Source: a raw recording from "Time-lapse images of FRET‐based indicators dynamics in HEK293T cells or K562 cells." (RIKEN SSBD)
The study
Clustered protocadherins are cell-surface adhesion proteins involved in neuronal self-recognition. The dataset tests FRET indicators of their binding between cells, comparing original with optimized linkers and matched with mismatched protocadherin pairs.

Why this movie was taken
It is one of several close-ups of a matched pair with optimized linkers. Two separately transfected live HEK293T populations were mixed and imaged 24 h later: one expresses mouse γB2 with the donor mTurquoise2 in EC1, the other γB2 with the acceptor Venus in EC5, both lacking the intracellular domain. Both panels show the same 27.6 x 7.2 µm field (0.046 µm per displayed pixel; raw 0.138). Top, cyan: donor, 405 nm excitation. Bottom, yellow: acceptor excited directly at 515 nm, so not a FRET channel. One confocal plane, 60 frames about 1.06 s apart, 0 to 62.4 s. Between frames 10 (9.5 s) and 11 (10.7 s) a 515 nm pulse was aimed at an undrawn circle 2.8 µm wide, about 46% from the left and 48% from the top, to bleach Venus. Donor brightening there would indicate FRET. Images are lightly smoothed, with fixed contrast per channel and no drift or fading correction; the brightest acceptor pixels saturate. Temperature is unknown.

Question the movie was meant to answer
Is there FRET between donor and acceptor γB2 at this cell-cell contact, judged from the donor signal before and after the acceptor is bleached?

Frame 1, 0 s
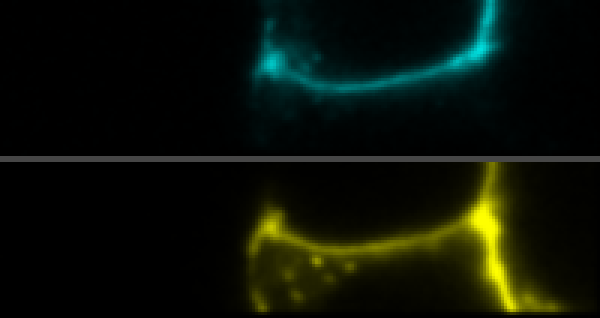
Two HEK293T cells are pressed together here, and γB2 protocadherin has gathered where they meet. The donor cell carries mTurquoise2 on EC1, the outermost domain, and its neighbour carries Venus on EC5. Structural work on clustered protocadherins shows that matched molecules bind head-to-tail across the gap through EC1-EC4, so EC1 of one lies near EC4 of its partner. That should bring the two fluorophores close enough for FRET, and cis pairing near the membrane can extend such dimers into zipper-like arrays.

Both markers trace the same curved contact and are concentrated at its two corners, as expected if γB2 from both cells accumulates there. Overlap at this resolution cannot prove binding, and membrane folds could also brighten the corners. Venus is strongest at the far corner and along the border running away from it, probably a contact between two acceptor cells. Venus puncta inside the acceptor cell, and fainter donor spots inside its partner, are probably secretory or endocytic vesicles.

The bleach will cover the weaker corner and adjoining contact. If Venus is quenching mTurquoise2 there, destroying it should brighten the donor locally. For now the contact is unbleached, so this frame supplies the baseline and says nothing yet about FRET.

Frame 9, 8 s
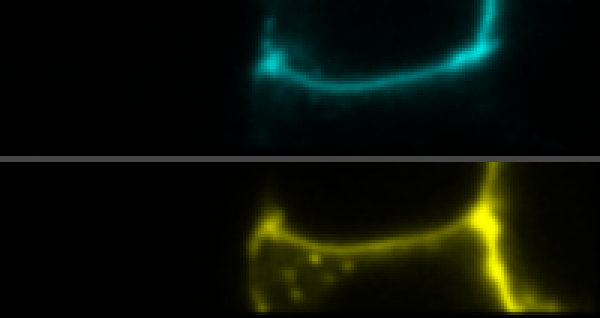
The contact holds steady over these 8 s: γB2 from both cells stays along the same curve with little overall change in brightness. That fits a pool that is trapped, or replaced as fast as it leaves, but a steady image cannot tell bound molecules from a balanced exchange of mobile ones.

The vesicles are livelier. In the donor cell, faint mTurquoise2 spots near the weaker corner appear and vanish between frames, probably small carriers crossing the focal plane. Most Venus puncta in the partner only jitter; the one nearest the contact shifts by roughly 0.1 µm toward it, with no sign of fusion.

Donor signal just inside the far corner also rearranges slightly, perhaps through small membrane movements. The donor therefore varies a little without any acceptor bleaching, so a convincing FRET response should exceed this variation, coincide with Venus loss and stay within the bleached region.

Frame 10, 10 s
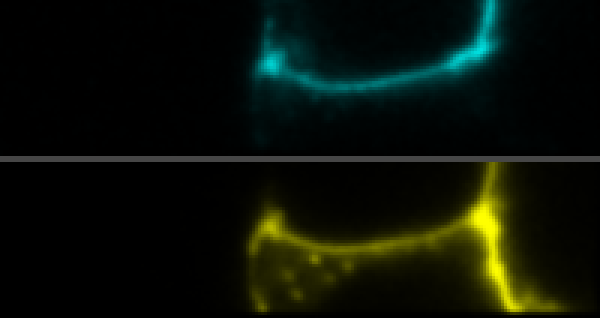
The contact is still unbleached: Venus fills the weaker corner, inside the coming target, so this is the last baseline view before the pulse. γB2 from both cells keeps to the same curve. mTurquoise2 along it shows no sustained gain or loss, and Venus has faded by only about 4-7% since the start, probably from imaging alone. Over about ten seconds the junction has neither spread nor retracted, so a sudden donor change after the pulse would be hard to blame on the cells shifting apart.

Inside the donor cell, the hazy mTurquoise2 signal beside the weaker corner has rearranged again, probably from vesicles or membrane folds passing through the focal plane. This lies close to the bleach site, so the donor response is best judged on the contact itself rather than in the adjacent cytoplasm. The Venus puncta in the partner cell hold nearly the same positions, as if tethered or confined. Binding remains untested.

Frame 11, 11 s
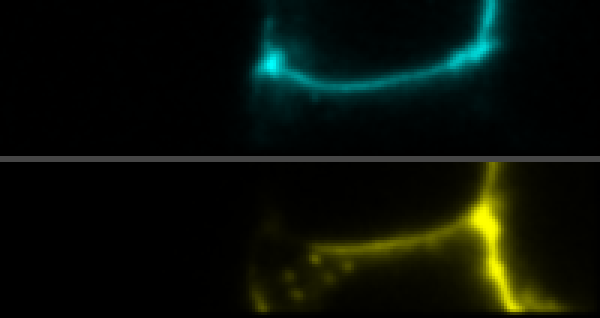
The 515 nm pulse has destroyed about 90% of the Venus at the weaker corner and adjoining contact, and mTurquoise2 on the partner cell brightens there by about 27% in the same frame, more than ten times its earlier frame-to-frame variation. That is what FRET predicts: with its acceptor gone, the donor emits energy it had been passing across the gap. Because each cell carries only one fluorophore, this points to γB2 from the two cells lying within about 10 nm, as a matched EC1-EC4 dimer would allow.

The proportional gain is alike at the corner and along the contact inside the target. Just beyond the edge, where Venus is only partly lost, it drops to under 10%, and the far corner does not change. One frame cannot exclude donor movement, a cyan-emitting Venus photoproduct, or mTurquoise2 photoactivated by the pulse, as 515 nm-range light does to other cyan proteins by 10-15% (PMC3072413). The faint donor haze on the acceptor side rises too, probably blur from a slanted contact.

Surviving Venus on the contact ends abruptly at the bleach edge, so little γB2 has mixed across it within about a second. Diffuse Venus inside the acceptor cell also dims, but the puncta outside the target persist.

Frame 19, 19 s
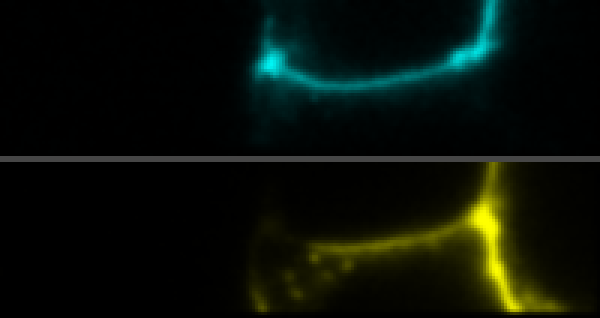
The γB2 at the contact is behaving as a trapped pool. Eight seconds after the pulse, the weaker corner remains nearly empty of Venus: it regained only 2-3% of its former signal in the first seconds, from a small mobile fraction or recovering Venus, and then stopped. Surviving Venus on the contact still ends at about the same place with little blurring. A freely diffusing membrane protein, at a typical 0.1 µm²/s, would have spread roughly a micron by now. This resolves the earlier ambiguity for the acceptor: balanced rapid exchange looks unlikely. Binding across the gap and zipper-like packing are probably what hold these molecules, which lack the intracellular domain; the related γB4 without that domain forms ordered zigzag arrays between HEK293 cells (PMC11830823). Crowding could contribute.

mTurquoise2 at the bleached corner also stays bright, as expected if donors remain beside bleached partners and few fresh acceptors arrive. This persistence argues against a passing vesicle, but not against a stable photoproduct.

Near the unbleached far corner, donor signal has gathered into a more distinct patch without obvious Venus loss, probably through membrane rearrangement. The total donor signal there has not risen, so this is redistribution, unlike the net gain at the bleached end.

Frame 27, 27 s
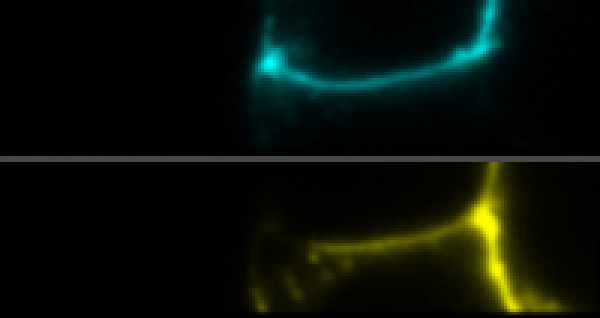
Venus-tagged γB2 is still barely moving along the contact. About 17 s after the pulse, the edge of the surviving Venus remains where it was and the weaker corner has not refilled, whereas free diffusion at 0.1 µm²/s would by now carry molecules nearly 2 µm. This strengthens the case for a trapped pool. mTurquoise2 at that corner stays bright, as expected if its bleached partners have not been replaced, though a lasting Venus photoproduct would look similar. The contact itself has bowed about 0.1 µm toward the donor cell, both markers together, so the two membranes move as one; a small focus change across a slanted contact could look the same.

The donor patch at the unbleached far corner has loosened again, so its earlier gathering was probably a reversible membrane movement.

Two Venus puncta deeper in the acceptor cell now appear as one elongated streak, their centres drawn from about 1.0 to 0.8 µm apart, perhaps vesicles drawn together or a tubule, but fusion is unresolved. A faint mTurquoise2 spur has reached just across the contact since the start, overlapping a Venus punctum. It could be a donor-cell protrusion or donor protein taken up by the acceptor cell. Spectral leakage is unlikely, because far brighter Venus on the border between the presumed acceptor cells gives almost no donor signal.

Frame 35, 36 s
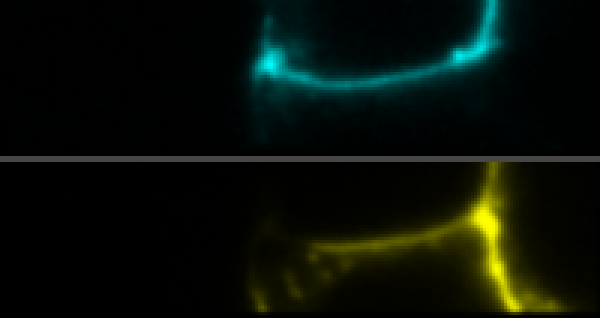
The donor membrane near the far corner has gathered mTurquoise2 into a compact patch again, this time within the last few seconds. Venus shows no matching loss there, so acceptor bleaching is an unlikely cause, although saturation at the nearby Venus peak could hide a small change. A fold, small protrusion or vesicle at the donor membrane is a more likely source. Its recurrence suggests that this part of the cell edge is active. The patch is nearly as bright as the bleached corner, but it only concentrates donor already present: total mTurquoise2 around the far corner stays at its starting level, whereas the bleached corner holds a net gain of about 30%. Timing separates them too, since that gain began with the pulse and has persisted, whereas this patch comes and goes.

The γB2 along the contact remains trapped. About 26 s after bleaching, the Venus edge has not advanced and the weaker corner has not refilled, though free diffusion at 0.1 µm²/s would reach over 2 µm. The deeper Venus streak persists without clear evidence of fusion.

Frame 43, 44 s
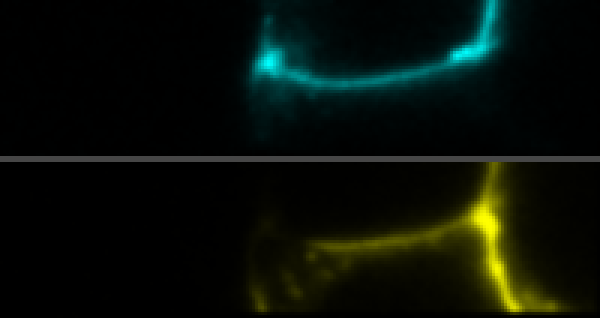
The donor membrane at the far corner remodels again: the compact mTurquoise2 patch stretches within a second or so into a short bar along the contact, then stays elongated with small changes in shape. Venus beside it shows no matching loss, so a fold or protrusion flattening against the neighbour is more likely than a change in FRET. A vesicle merging with the membrane is possible but not resolved.

The bleached end shows little change. About 34 s after the pulse, the weaker corner still holds only a trace of Venus and the surviving edge has not advanced, although free diffusion at 0.1 µm²/s would reach about 2.6 µm, well beyond the bleach circle's 1.4 µm radius. Most Venus-tagged γB2 here is therefore effectively immobile on this timescale. mTurquoise2 at that corner remains bright, consistent with donors still facing bleached partners. Donor haze on the acceptor side is slightly stronger, probably from thin membrane extensions or vesicles moving through focus.

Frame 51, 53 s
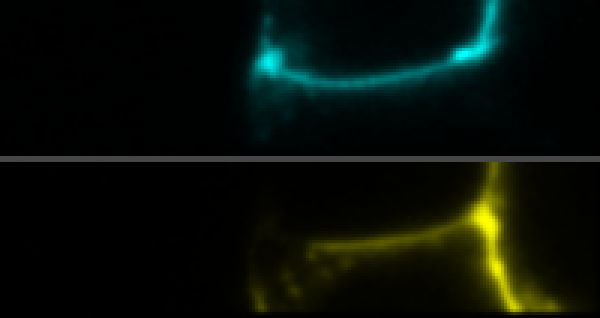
The pool of γB2 in the contact stays in a quasi-steady state, which tightens the limit on its mobility. About 43 s after the pulse, the weaker corner is still almost without Venus and the surviving edge remains sharp. If that edge has spread by less than about 0.3 µm, roughly the optical resolution, the effective diffusion of Venus-tagged γB2 is at most about 0.001 µm²/s, some hundredfold below a typical free membrane protein. That is a rough estimate, and it does not measure donor mobility.

mTurquoise2 at the bleached corner remains bright, so this contact alone cannot separate FRET from a stable photoproduct. At the far corner, the donor bar persists with slight changes in shape and no clear Venus loss.

The contact has now bowed nearly 0.2 µm toward the donor cell, with both markers still together, through slow cell movement or a small focus change. The Venus punctum beside the bleach edge has travelled about as far with it, so its abutting the contact does not show delivery to the membrane. The deeper streak still looks two-lobed, making fusion less likely.

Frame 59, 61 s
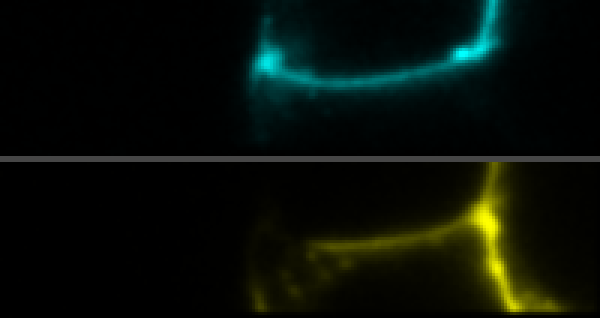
The γB2 contact ends the movie almost as the pulse left it. About 51 s after bleaching, the weaker corner is still nearly empty of Venus and the surviving edge remains sharp, so most acceptor γB2 there has not exchanged. mTurquoise2 over the target as a whole stays about 28% above its starting level, in line with FRET lost when its partners were bleached. Along the adjoining contact the donor gain has slipped from about 30% to below 20% without Venus returning, probably because the membrane there has shifted rather than because FRET resumed. The movie therefore supports close trans pairing, but on its own it cannot exclude a stable photoproduct.

At the far corner, the donor bar shrinks and dims slightly, then recovers within a few seconds without visible Venus loss, again probably membrane movement.

The faint mTurquoise2 spur still overlaps the Venus punctum beside the bleach edge. Its Venus has faded to a fraction of its initial contrast while the donor spur persists, further evidence against leakage. Donor γB2 taken up with its partner, or a small protrusion, could explain it.

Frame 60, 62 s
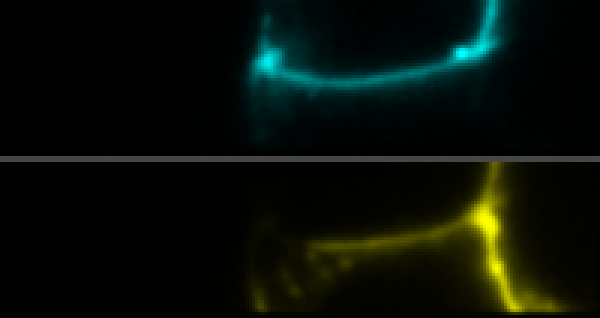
The γB2 contact does not visibly change over this last second. Venus still ends sharply at the bleach edge, the weaker corner remains nearly empty of it, and mTurquoise2 there stays bright, so the acceptor pool remains trapped to the end of the recording. The donor haze beside that corner thins slightly, no more than its usual flicker, and probably reflects small vesicles or membrane folds leaving focus. The far-corner donor bar also holds its place, and the faint mTurquoise2 spur at the bleach edge is still there.

The movie's answer therefore stands: a donor gain of about 28% that began with the pulse and lasted about 52 s supports FRET between γB2 on the two cells, with an apparent efficiency near 22%. A mismatched contact from the same dataset, bleached just as deeply, gains only about 5%, so a Venus photoproduct or photoactivated donor is unlikely to explain most of it. Donor-only and acceptor-only cells would settle the remainder.

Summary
Matched γB2 protocadherins gather where the donor cell (mTurquoise2 on EC1) meets the acceptor cell (Venus on EC5). In structural studies, matched molecules bind head-to-tail through EC1-EC4, which should bring these tags close across the gap. From 0 to 9.5 s, both markers hold the same curved contact, peaking at its corners, while small vesicles flicker or jitter.

By 10.7 s the pulse has removed about 90% of the Venus from the weaker corner and adjoining contact, and mTurquoise2 brightens there by about 27% at once. The corner donor stays bright to 62 s. Venus regains only 2-3% within the first seconds and then nothing, even after allowing for the roughly 20% fading of unbleached Venus, and its surviving edge stays sharp for about 52 s. Most acceptor γB2 is therefore effectively immobile, probably held by trans binding and lateral packing; γB4 without its intracellular domain forms ordered zigzag arrays between cells (PMC11830823). Meanwhile the contact bows up to about 0.2 µm toward the donor cell, and donor membrane at the far corner remodels repeatedly without visible Venus loss, gathering from 12 s, loosening by 27 s, regathering by 36 s and forming a bar from about 37 s.

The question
Yes, probably: the movie supports FRET, and a mismatched control strengthens it. Between 9.5 and 10.7 s, mTurquoise2 rises by about 27% as Venus is lost, in similar proportion at the weaker corner and along the contact inside the target, and by under 10% just beyond it. Over the target as a whole the gain persists to 62 s (compare 0, 11, 27 and 62 s), as expected if trapped donors still face bleached partners. The apparent FRET efficiency is about 22%, which suggests γB2 tags on the two cells lie within about 10 nm. The unbleached far corner forms equally bright spots, but its total donor signal never rises above baseline by more than a few per cent, so it is no rival to the gain. A Venus photoproduct or donor photoactivation (10-15% in other cyan proteins, PMC3072413) could also appear with the pulse and persist. However, a mismatched pair in this dataset (γB2γA3 chimera donor, γB2 acceptor), bleached as deeply, gains only about 5%, against 36% and 52% in two other matched contacts. One mismatched contact is not a full control set, and acceptor-only and donor-only cells are still needed.

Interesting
1. The contact bows slowly, by up to about 0.2 µm, toward the donor cell with both markers and the nearest Venus punctum moving together. The shift is clear; its cause is not. The acceptor cell may be pushing in, or focus may drift across a slanted contact. Z-stacks and a membrane dye would tell.

2. The donor membrane at the far corner repeatedly gathers mTurquoise2. The recurrence is clear; its cause is not. Total donor there hardly changes, so it is redistribution. Folds or protrusions driven by actin are plausible. An independent membrane dye, z-stacks and actin inhibition would show whether membrane or γB2 itself accumulates.

3. A faint mTurquoise2 spur lies across the contact and overlaps a Venus punctum throughout the movie. Leakage is unlikely, since brighter Venus elsewhere gives almost no donor signal. The acceptor cell may have internalized donor γB2 with its partner, but a donor protrusion is equally possible. Confidence is low. A donor-cell membrane marker, endocytic markers, 3D imaging and dynamin inhibition could separate these.

